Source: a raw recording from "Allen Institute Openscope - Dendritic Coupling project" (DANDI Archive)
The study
Awake, head-fixed mice free to run on a wheel watch Gabor-patch sequences or natural movies, to which they are habituated before patterns are violated in later sessions. Two depths of visual cortex are imaged at once with a dual-beam two-photon mesoscope.

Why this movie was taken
It is one of many recordings, not chosen for what it shows. Male mouse 631188 (Rbp4-Cre;Camk2a-tTA;Ai93, 141 days old), anteromedial visual area; layer 5 pyramidal neurons express GCaMP6f (brighter when calcium rises with activity). Left panel: nominal depth 15 µm, aimed at apical dendrites. Right: 295 µm, aimed at cell bodies. A bright cell can ghost at the same spot in the other panel (crosstalk). Blank screen 0 to 9.9 s, then regular Gabor sequences to 44.4 s (four 0.3 s images and a 0.3 s blank, every 1.5 s), no violations. Recorded running speed is 0 throughout. 160 frames, each averaging 3 raw frames taken at 10.7 Hz (about 0.28 s per frame), so faster events are blurred. Motion-corrected and denoised by the authors; fixed contrast set separately per panel, so brightness cannot be compared between them. Scale not recorded; the picture may be rotated or mirrored.

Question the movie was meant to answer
How does activity in apical dendrites relate to activity in cell bodies while visual input is regular, and does either change between blank screen and Gabor sequences?

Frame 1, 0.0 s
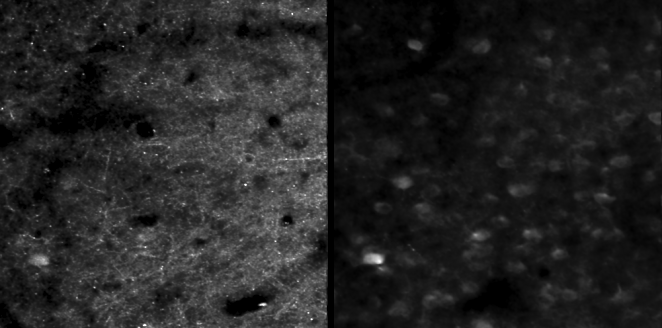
Layer 5 pyramidal neurons span the cortical depth: their somata collect local and feedforward input and fire the output spikes, while an apical dendrite climbs to layer 1, where its tuft receives long-range feedback. From other work, somatic spikes can back-propagate into the tuft, and strong tuft input can trigger dendritic calcium spikes that promote bursting, so the two compartments can be coupled or partly independent. The experiment asks how they relate as a blank screen gives way to predictable Gabor sequences.

In the superficial plane, GCaMP6f fills a dense mesh of fine processes and bright puncta, with one long, straight branch, probably a tuft dendrite, running within the plane. Dark gaps are probably blood vessels or unlabelled cells. In the deeper plane, scattered somata appear, several as rings because the indicator is largely excluded from the nucleus. One soma far outshines its neighbours; the blob at the matching spot in the superficial plane is probably its crosstalk ghost, not a layer 1 cell.

The mouse is stationary before a blank screen, so this is spontaneous baseline. Most somata are dim, consistent with sparse firing, but a single frame cannot separate calcium from indicator expression, nor link any branch to its parent soma.

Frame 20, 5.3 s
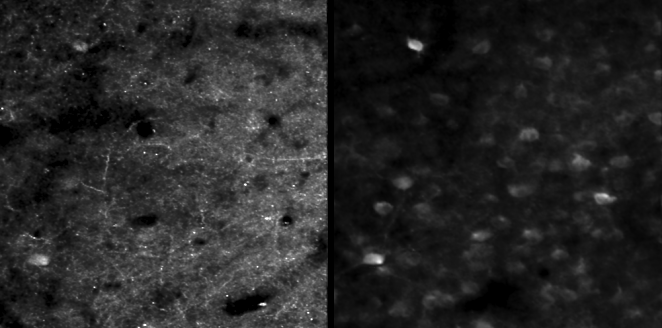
Layer 5 neurons move from sparse, one-at-a-time firing to a brief overlap of several cells, still before a blank screen. One soma's GCaMP6f signal rises by 0.8 s, stays high at 1.7 s and fades by about 3.6 s, as expected of a short spike burst followed by calcium clearance and slow indicator decay. The brightest soma then fires a modest burst: it dims slowly over the first 3 s, jumps by about half at 3.4 s and decays again by 5 s, so its brightness is not just expression. From 4.7 to 5.3 s several scattered somata switch on one after another. With the mouse still and the screen blank, shared recurrent drive or an arousal fluctuation is a plausible cause, though chance overlap is possible.

In layer 1, a straight branch and, more weakly, a neighbouring oblique segment brighten and peak at 3.4 s, in step with the brightest soma, where the deep plane shows no matching process. They may be part of its tuft, though one shared event is thin evidence. The new superficial blob matches the newly active soma near the vessel, which supports the crosstalk reading.

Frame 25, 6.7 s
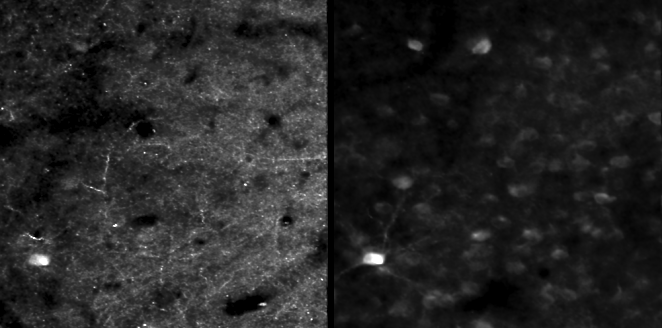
Activity passes from the earlier group to other layer 5 cells, then ends in one strong event that reaches the dendrites. Several somata bright at 5.3 s dim within about half a second, while others take over: one in the upper field and one below the close pair peak near 5.9 s and decay, and another climbs to a maximum near 6.4 s. This staggered turnover suggests loosely linked bursts rather than one synchronous volley.

In layer 1, a cluster of collinear and neighbouring segments rises at 5.6 s, peaks at 5.9 s and is nearly gone by 6.4 s. They probably belong to one tuft. The two somata that peak at 5.9 s share that time course almost exactly, so either could be the parent, but a single event cannot choose between them.

The persistently bright soma then brightens sharply at 6.7 s, revealing processes leaving it. The straight and oblique branches, plus a short one near its ghost, brighten too, as the first two did with its smaller burst at 3.4 s. The deep plane barely changes at those places, arguing against crosstalk. They may be this cell's tuft, with back-propagating spikes or a dendritic spike involved.

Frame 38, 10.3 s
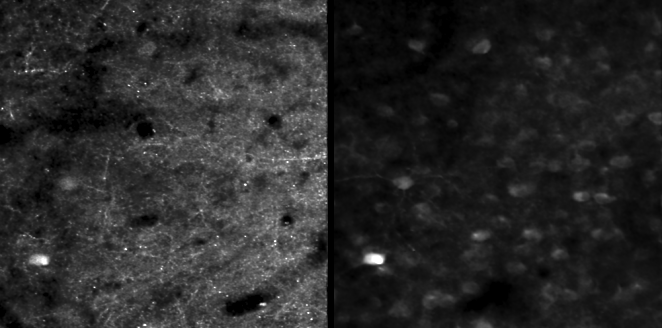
The large burst in the brightest layer 5 cell peaks and then clears, and as the Gabors begin activity appears elsewhere. From 7.0 to 7.3 s this neuron's calcium fills several dendrites radiating from its soma, while the straight, oblique and short layer 1 branches peak too, at 7.0 s. Both sets fade sharply by 7.8 s. This second shared time course strengthens the idea that the branches are its tuft, though it cannot show whether soma or tuft led. Thin dendrites probably clear calcium faster because of their high surface-to-volume ratio; in V1 layer 5 cells, too, calcium signals rise and decay more slowly in the soma than in dendrites (PMC6974354). The soma stays at display saturation, but its ghost dims by about a quarter by 10.3 s, so its calcium is falling. The two somata near the vessel dim over the same period.

By 10.3 s, about 0.4 s after Gabor onset, a different layer 1 branch cluster and scattered puncta light up, and the cell above the brightest soma shows lateral processes more clearly. One of a close pair of somata brightens, but it also did so at 7.8 s during the blank. A visual response is plausible, but one onset cannot separate it from spontaneous firing.

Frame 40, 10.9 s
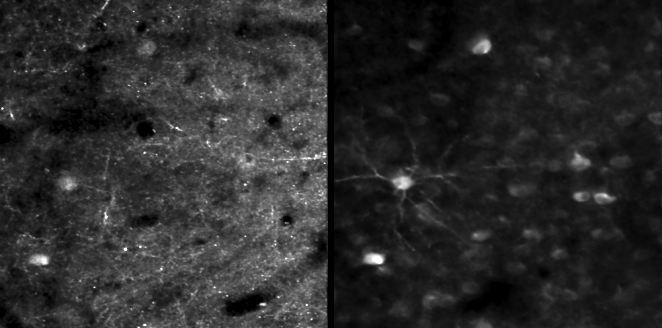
Several layer 5 cells enter a stronger active phase during the first Gabor sequence, led by the neuron above the persistently bright soma. Its soma and neighbouring dendrites rise together from 10.3 to 10.9 s, until a star of probably basal dendrites stands out. This progressive rise fits repeated spiking that outpaces calcium clearance, with spikes back-propagating into the dendrites, though local synaptic calcium may add to it.

A soma near the top climbs in parallel. Another soma lights up mainly between 10.6 and 10.9 s, as does the second cell of the close pair. These differing onsets could reflect tuning to successive images, or the same staggered firing seen during the blank.

In layer 1, the cluster active at 10.3 s fades, while short segments elsewhere flare by 10.9 s, including one along the vertical branch near the star cell's ghost. Their timing is compatible with tuft activation, but no parent can be assigned. The rounded blobs matching active somata are probably crosstalk.

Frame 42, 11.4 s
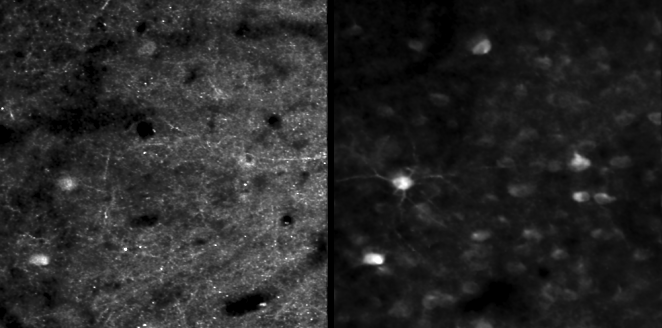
The layer 5 active phase winds down around the short blank that ends the first Gabor sequence, and calcium leaves thin dendrites before cell bodies. The star cell's dendrites weaken by 11.2 s and are mostly faint at 11.4 s, yet its soma stays bright. This fits a drop in spiking with faster clearance in thin processes, as after the 7.3 s burst; slow indicator decay means a bright soma need not still be firing.

The other somata are not in step: the top cell and the second of the close pair are already declining, while the first of the pair and the soma above it peak at 11.2 s and then ease. Their staggered turnover continues.

In layer 1, the oblique segment beside the vessel and several short segments stay bright to 11.2 s, then fade together by 11.4 s. Shared loss of drive is plausible, but it doesn't identify their parents. Loss of visual drive may contribute, although spontaneous bursts ended just as quickly, so one cycle cannot show stimulus locking.

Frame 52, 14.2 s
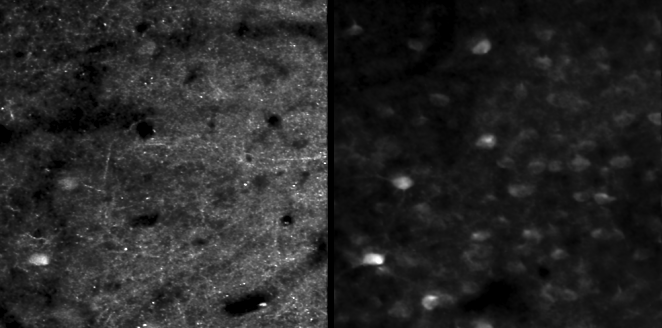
Layer 5 returns to sparse, one-cell-at-a-time firing through the second and third Gabor sequences. The star cell and the group beside the close pair do not repeat their first-sequence burst: the group is mostly dim by 12.0 s, while the star cell's soma decays over seconds and its dendrites largely disappear. This weakens a simple image-locked response for these cells; onset-related arousal, adaptation or spontaneous firing could explain the first burst.

Other cells take brief turns. A faint cell with an upright process above the star cell rises at 11.7 s, the top cell rebounds to its highest level at 12.0 s and decays, and a corner cell flares at 12.8 s. By 14.2 s, two distant somata, one beside the vessel, have switched on together within about half a second, too late to show decay.

In layer 1, the star cell's ghost dims with its soma. The persistently bright soma rises only slightly at 12.8 to 13.1 s, and the straight and oblique branches hardly change, so they tell us little about parentage here. A lobe low on its flank brightens at 13.4 to 13.7 s as that soma falls, so it may belong to an overlapping cell. The top cell's strong rebound brings no clear branch flare, only its ghost.

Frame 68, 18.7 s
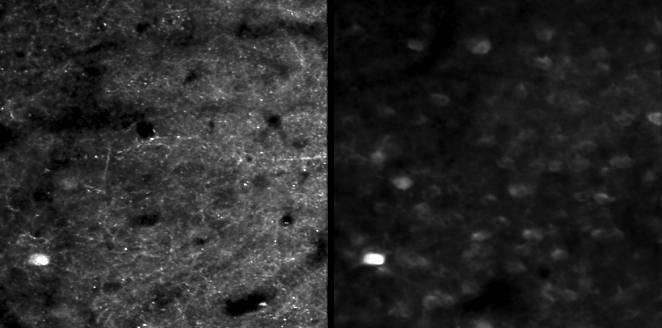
The persistently bright layer 5 neuron enters another burst, while other cells keep taking brief turns. Its soma is relatively dim at 15.1 s and near saturation by 15.6 s, when its radiating dendrites also stand out. These processes weaken by 18.7 s while the soma stays bright. This again fits repeated spikes invading the dendrites, with slower somatic decay; its ghost stops dimming near 17.9 s and brightens slightly by 18.7 s, so some firing probably continues. A lobe on its upper flank flares at 16.5 to 16.8 s.

The two somata that switched on at 14.2 s are mostly dim by 15.1 s, consistent with short bursts. At 14.8 s one member of the close pair, the angular cell above it and a lower-field soma rise together, weakly. A cell near the top vessel peaks at about 15.6 s, another left of the star cell at 16.5 s, and the cell with an upright process at 17.9 s. No cell visibly repeats with each Gabor cycle.

In layer 1, the straight, oblique and short branches linked to the bright cell peak at 15.9 s, more weakly than at 7.0 s, again compatible with its tuft. A beaded branch beside the vessel strengthens from 17.9 s, after that cell's deep dendrites have faded, suggesting another parent or local dendritic activity.

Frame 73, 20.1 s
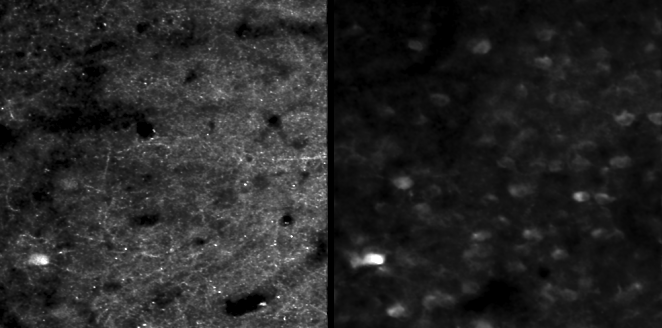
Several layer 5 neurons burst together for about a second, and a separate set of layer 1 processes flares alongside them. One soma near the far edge rises first, at 19.0 s. The cell above it, the left member of the close pair, a soma below that pair and the lower-field soma climb by 19.3 s, peak around 19.3 to 19.5 s, then decay. The left pair cell and the lower-field soma also rose together at 14.8 s, but the angular cell above the pair stays quiet this time. The rapid rise and slower fall fit short spike bursts. The sequence began at about 18.9 s, so a response to its early images is possible, but the preceding sequences did not evoke a burst of this size, leaving shared spontaneous drive equally plausible.

In layer 1, a vertical segment, a long oblique branch near the vessel and a short piece beside the bright cell's ghost appear by 19.3 s and largely fade by 19.8 to 20.1 s. The deep plane shows almost no change at those places, which argues against crosstalk. Their time course matches the lower-field soma and the cell above the edge soma, so coupled tufts are plausible, but a shared burst cannot assign parents.

The persistently bright soma's ghost dims by 20.1 s, showing decay hidden by saturation, while the lobe low on its flank brightens. As that soma is falling, an overlapping cell is more likely than its own process.

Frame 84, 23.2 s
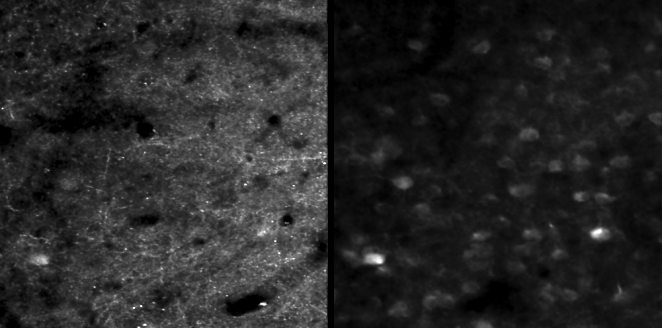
Layer 5 makes only two brief single-cell turns through most of one Gabor sequence, then several cells burst in succession during the next. From 20.1 to 21.8 s the earlier group decays, while a soma near the top edge flares at 20.4 s and one in the upper field at 20.7 to 20.9 s, each for about half a second. One member of the close pair then recovers by 22.1 s and peaks at 22.3 s, and at 22.6 s another soma and a cell with a thick, upright process flare. Most fade by 23.2 s, as a previously dim soma below the pair becomes very bright within about half a second, probably from a fresh spike burst. A full sequence with so little response again argues against a reliable population response to each cycle.

In layer 1, several bright segments, including a long oblique branch near the corner, rise at 22.3 s, peak at 22.6 s and are nearly gone by 23.2 s. The corner branch best follows the upright-process cell and the soma that flared with it, not the late soma, whose new superficial blob is probably crosstalk. Shared tuft drive or dendritic spikes are possible; parents remain unknown.

The upper lobe beside the persistently bright soma, separate from the low one that lit at 20.1 s, peaks at 22.1 s without a matching rise in that soma, favouring an overlapping neighbour over its own process.

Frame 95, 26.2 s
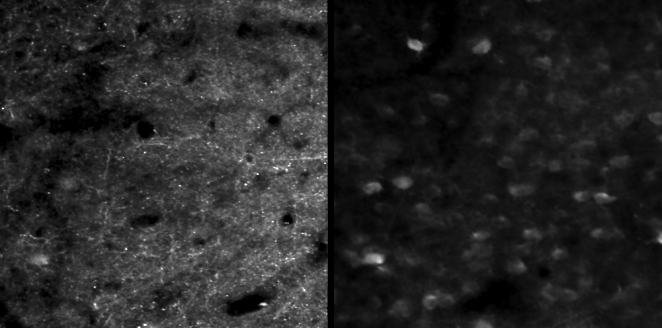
Layer 5 activity passes to one strongly bursting cell, then to several new cells. The soma bright at 23.2 s decays by 24.3 s, fitting a short burst. The cell to the right of the upper vessel brightens only slightly at 23.7 s, jumps at 24.0 s, peaks at 24.3 s, then declines over about two seconds. Around 25.9 s both members of the close pair and a soma beside the lower vessel rise briefly together. By 26.2 s the cell across the upper vessel, one left of the star cell and another at the field's edge have switched on, too late to show decay. These turns again lack a shared phase of the Gabor cycle.

In layer 1, a short process close to the bursting cell's ghost is already about half way up at 23.7 s, strongest at 24.0 s and falling by 24.3 s, when the soma peaks. The deep plane barely changes at its position, so it is unlikely to be crosstalk. It may be a tuft branch activated with or before strong somatic firing, but slower somatic signals and frame averaging leave the order uncertain. The same cell's burst at 12.0 s was at least as strong and did not light this branch, so either the tuft is not always recruited or another cell is the parent. The rounded ghost itself appears only with the soma.

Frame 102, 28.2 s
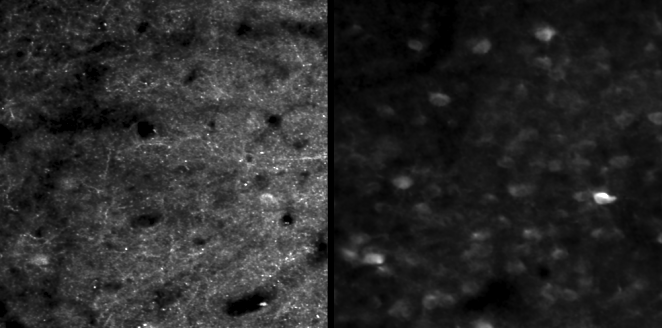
Layer 5 continues its brief bursts, then two distant cells fire strongly together while layer 1 shows little but a ghost. The cell across the upper vessel and the one left of the star cell fade over about a second, completing short bursts. At 26.8 s a ringed soma in the upper field, a cell at the bottom edge and the cell at the side edge near the lower vessel are bright together, and another upper-field soma follows at 27.1 s. The upper lobe beside the persistently bright soma peaks around 27.4 s without that soma rising, again favouring an overlapping neighbour.

At 27.9 s, one member of the close pair jumps to near saturation and a soma near the top edge rises with it; a third cell follows by 28.2 s. A Gabor sequence starts at about 27.9 s, but frame averaging cannot show whether firing preceded it.

In layer 1, oblique segments near the side edge and lower vessel flare at 26.8 s and fade by 27.4 s, in step with the side-edge cell, a plausible parent. The later bursts bring mainly a rounded crosstalk ghost, with no clear branch flare. In V1, about 40% of layer 5 somatic events fade before the distal tuft (PMC6974354), so weak spike invasion could explain this, as could tufts outside the imaged plane.

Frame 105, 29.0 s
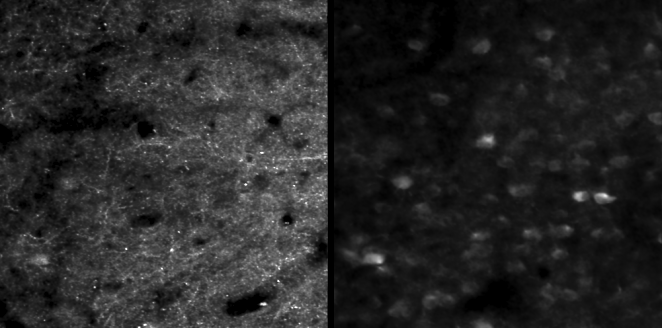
Layer 5 activity passes from one member of the close pair to its neighbour, then to two more distant cells, all within one Gabor sequence. The neighbour climbs at 28.5 s and peaks near 28.8 s, while its partner cools from near saturation until its ringed soma is visible again. A soma in mid-field and another below the pair switch on at 28.8 s and remain bright at 29.0 s, as the top-edge cell fades. These steps could reflect tuning to successive images. If this is the same pair, its staggered firing in the first sequence was similar, but intervening cycles did not repeat it reliably, so staggered recurrent drive remains plausible.

In layer 1, the first cell's crosstalk ghost nearly vanishes by 28.8 s, which supports a short burst whose decay was partly hidden by saturation. A small punctum brightens with no matching deep soma, perhaps local calcium in a spine or thin process. No branch flares with the new somata, so somatic bursts again occur without visible tuft activation in this plane.

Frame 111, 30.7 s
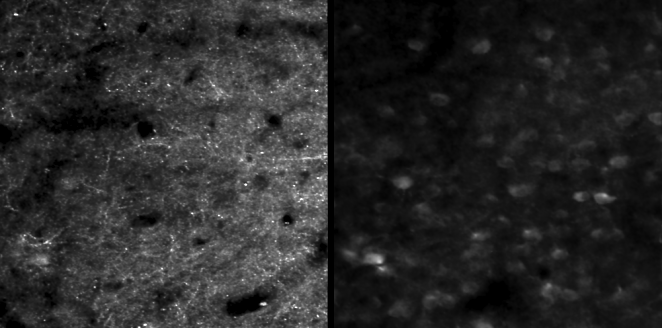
Layer 5 keeps passing activity between single cells, and here a layer 1 branch rises slightly ahead of a somatic burst. The mid-field soma and the one below the close pair fade within about half a second, completing short bursts. A long, straight layer 1 branch near the field edge then rises at 29.6 s, just after a Gabor sequence begins, peaks at 29.9 s and weakens. The soma to the right of the angular cell starts rising at 29.6 s, when the branch is already more than half way up, and also peaks at 29.9 s. Both also brightened together at 19.0 s. Tuft input or a dendritic spike preceding output is possible, but slower somatic signals, frame averaging or a different parent could explain so small a lag.

The upper lobe beside the persistently bright soma peaks at 29.6 s, again without that soma following. A small structure on its other side brightens at 30.4 s, then forked layer 1 processes near its ghost flare at 30.7 s, around the blank, although the bright soma stays flat. The deep plane does not change under the fork, so local tuft activation or another parent is plausible. A lower soma is just brightening at 30.7 s.

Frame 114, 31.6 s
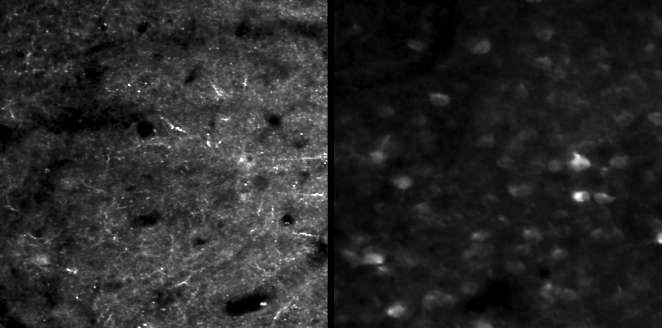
Several layer 5 neurons burst together early in a Gabor sequence that began at about 30.9 s, and many layer 1 processes flare with them. The soma near the lower vessel leads at 31.0 s and fades quickly. By 31.3 s the left member of the close pair, an edge cell, the lower-field soma and a cell with an upright process are rising. The angular cell above the pair is only modestly brighter then, but jumps to near saturation by 31.6 s, fitting rapid spiking. The left pair cell and lower-field soma also burst together at 19.3 s, and all three rose at 14.8 s, so a recurring ensemble is possible; most intervening cycles did not evoke it, and the angular cell did not join at 19.3 s.

In layer 1, the forked processes fade by 31.0 s. Short segments near the field edge and lower field light up by 31.3 s, then a branch cluster beside the vessel and a V-shaped pair strengthen at 31.6 s. That same cluster flared at 10.9 to 11.2 s, the only earlier strong burst of the angular cell, which makes it that cell's likely tuft. The edge segments pair with the edge cell, as at 26.8 s, and the lower segments with the lower-field soma, as at 19.3 s. The deep plane barely changes beneath these branches, so shared soma–tuft recruitment is the best reading. The blob matching the angular cell is probably crosstalk.

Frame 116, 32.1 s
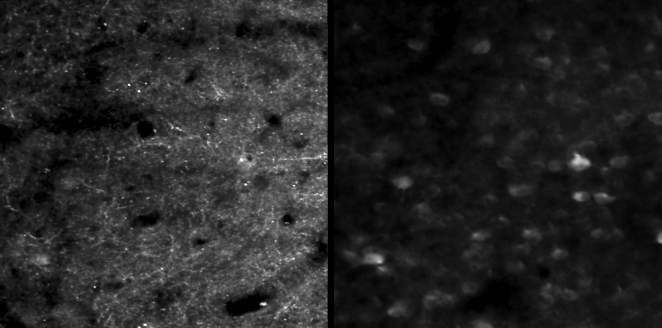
The shared burst ends within about half a second, and layer 1 processes lose calcium alongside most of the layer 5 somata. The segments near the field edge and lower field weaken by 31.8 s, while the V-shaped pair and the cluster beside the vessel hold longer, then sink toward baseline by 32.1 s. The lower-field soma, the left member of the close pair and the cell with the upright process also decline, that process disappearing almost completely. This fits a brief bout of spiking followed by calcium clearance. The fall begins while Gabors are still on, before the blank due at about 32.1 s, so loss of the image cannot have started it.

The angular cell decays later. Its soma remains very bright, but its crosstalk ghost dims by 32.1 s, suggesting that its calcium is falling too, partly hidden by saturation. One straight layer 1 branch stays visible, though strong expression could explain that as well as continued activity.

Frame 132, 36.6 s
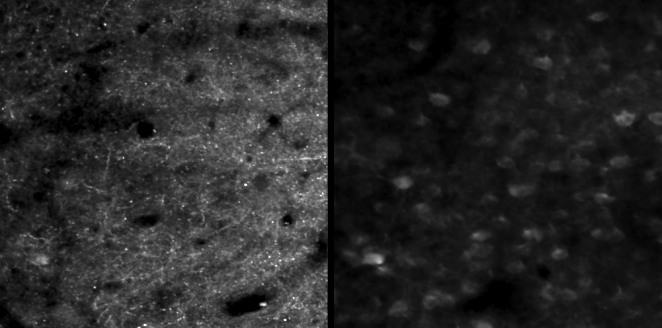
Layer 5 clears calcium from the shared burst and enters a quiet stretch in which almost three full Gabor sequences pass without a comparable population response. The angular cell falls from still bright at 32.1 s to dim by 34.3 s, its crosstalk ghost already nearly gone by 33.0 s. The left member of the close pair fades with it, fitting an end to strong spiking followed by slow indicator decay.

Only a few cells fire meanwhile. The angular cell's right-hand neighbour peaks near 33.2 s as that cell declines, then decays over a second or more. The upper lobe beside the persistently bright soma flares at 33.0 to 33.5 s without a matching rise in that soma, again favouring a separate neighbour. Two upper-field cells brighten briefly at 35.5 s, and by 36.6 s a ringed soma and a top-edge cell have switched on near the end of a sequence.

Layer 1 stays quiet too, with no clear branch flare accompanying these somata. The edge branch that rose with the right-hand neighbour at 29.9 s does not do so at 33.2 s, so that pairing is not fixed. The straight branch persists, so expression probably explains much of its signal. Both compartments falling quiet fits shared drive, though absent flares may reflect tufts outside the plane.

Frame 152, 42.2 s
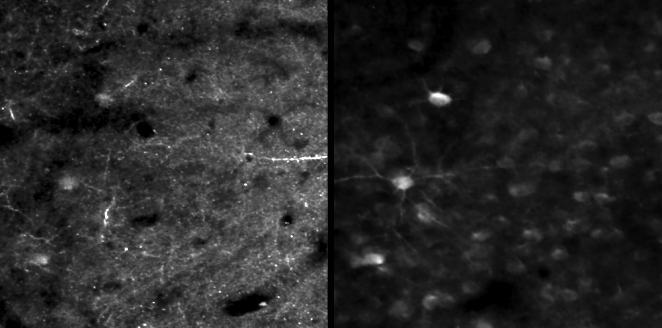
Layer 5 stays sparse for about five seconds, then the star cell and a soma above it burst together, along with several layer 1 branches. Before that, separate cells take brief turns: an upper-field soma flares at 37.1 s and a short layer 1 segment at 37.4 s, while the left pair cell, the upright-process cell and the cell beside the upper vessel overlap near 40.5 s. The persistently bright soma rises at 38.5 s and peaks at 38.8 s. The oblique and forked layer 1 processes flare with it, the oblique one already climbing at 38.2 s and highest at 38.5 s. By 39.4 s these processes have faded while the soma stays bright, repeating the pairing that suggested they are its tuft; the small lead could reflect slower somatic kinetics.

By 42.2 s, calcium fills the star cell's radiating dendrites and the upper soma nears saturation. Both rise after 41.6 s, within a sequence that began at about 41.4 s. The star cell also burst early in the first sequence, but most cycles between evoked nothing similar, so image drive and spontaneous co-activation both remain possible.

In layer 1, the long straight edge branch, a vertical segment and a short piece near the upper soma's ghost flare without matching deep processes. The edge branch and vertical segment also rose with the star cell at 10.9 s, so shared soma–tuft recruitment is plausible, but parents and order are unresolved.

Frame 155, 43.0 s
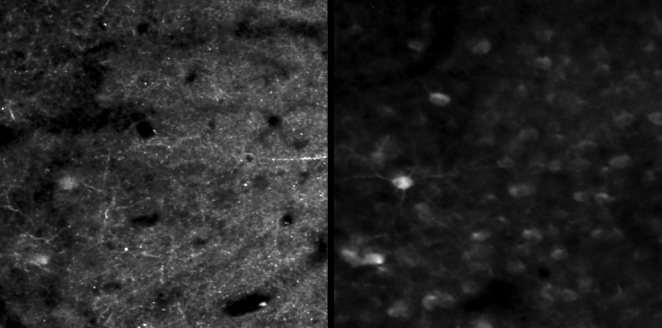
The paired layer 5 burst ends cell by cell. The upper soma is already falling by 42.4 s, while the star cell's soma and radiating dendrites peak then. By 43.0 s the upper soma is much dimmer, and the star cell has lost calcium from most dendrites but little from its soma, again fitting faster clearance in thin processes. The upper cell's decline begins before the blank due at about 42.6 s, so loss of the image did not start it.

Layer 1 separates in time too. The short piece near the upper soma's ghost fades at 42.4 s and is gone by 42.7 s, whereas the edge branch and vertical segment hold until 42.4 s, then weaken. The short piece may therefore belong with the upper cell and the vertical segment with the star cell, as during its first-sequence burst, though two pairings cannot prove parentage.

The lobe beside the persistently bright soma rises again while that soma barely changes, favouring a separate neighbour.

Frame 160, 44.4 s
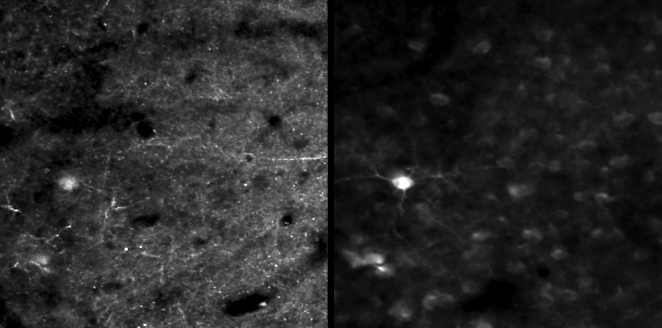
The star cell starts a second burst about two seconds after its last, and this time layer 1 processes rise slightly ahead of its soma. Its calcium drains to about 43.6 s. At 44.1 s the upper end of the vertical layer 1 segment and a short side branch brighten clearly, about half of their rise or more, when the soma has made about a quarter of its own. By 44.4 s the soma is near saturation and its radiating dendrites are refilling. This again pairs the segment with the star cell, but its lower stretch, brightest at 42.2 to 42.4 s, now hardly changes, so recruitment differs along it or two processes overlap. Tuft input leading output is possible, though slower somatic signals or another parent could explain the lag. The burst comes near the closing blank of the sequence, unlike its earlier ones, which weakens locking to a particular image.

Forked and edge processes in layer 1 also flare from 44.1 s, and the small structure beside the persistently bright soma follows at 44.4 s, while that soma does not rise. A similar pairing near 30.5 s makes the fork's assignment to that soma less secure. Otherwise layer 5 is quiet: the upper soma fades, and one close-pair cell brightens briefly at 43.6 s.

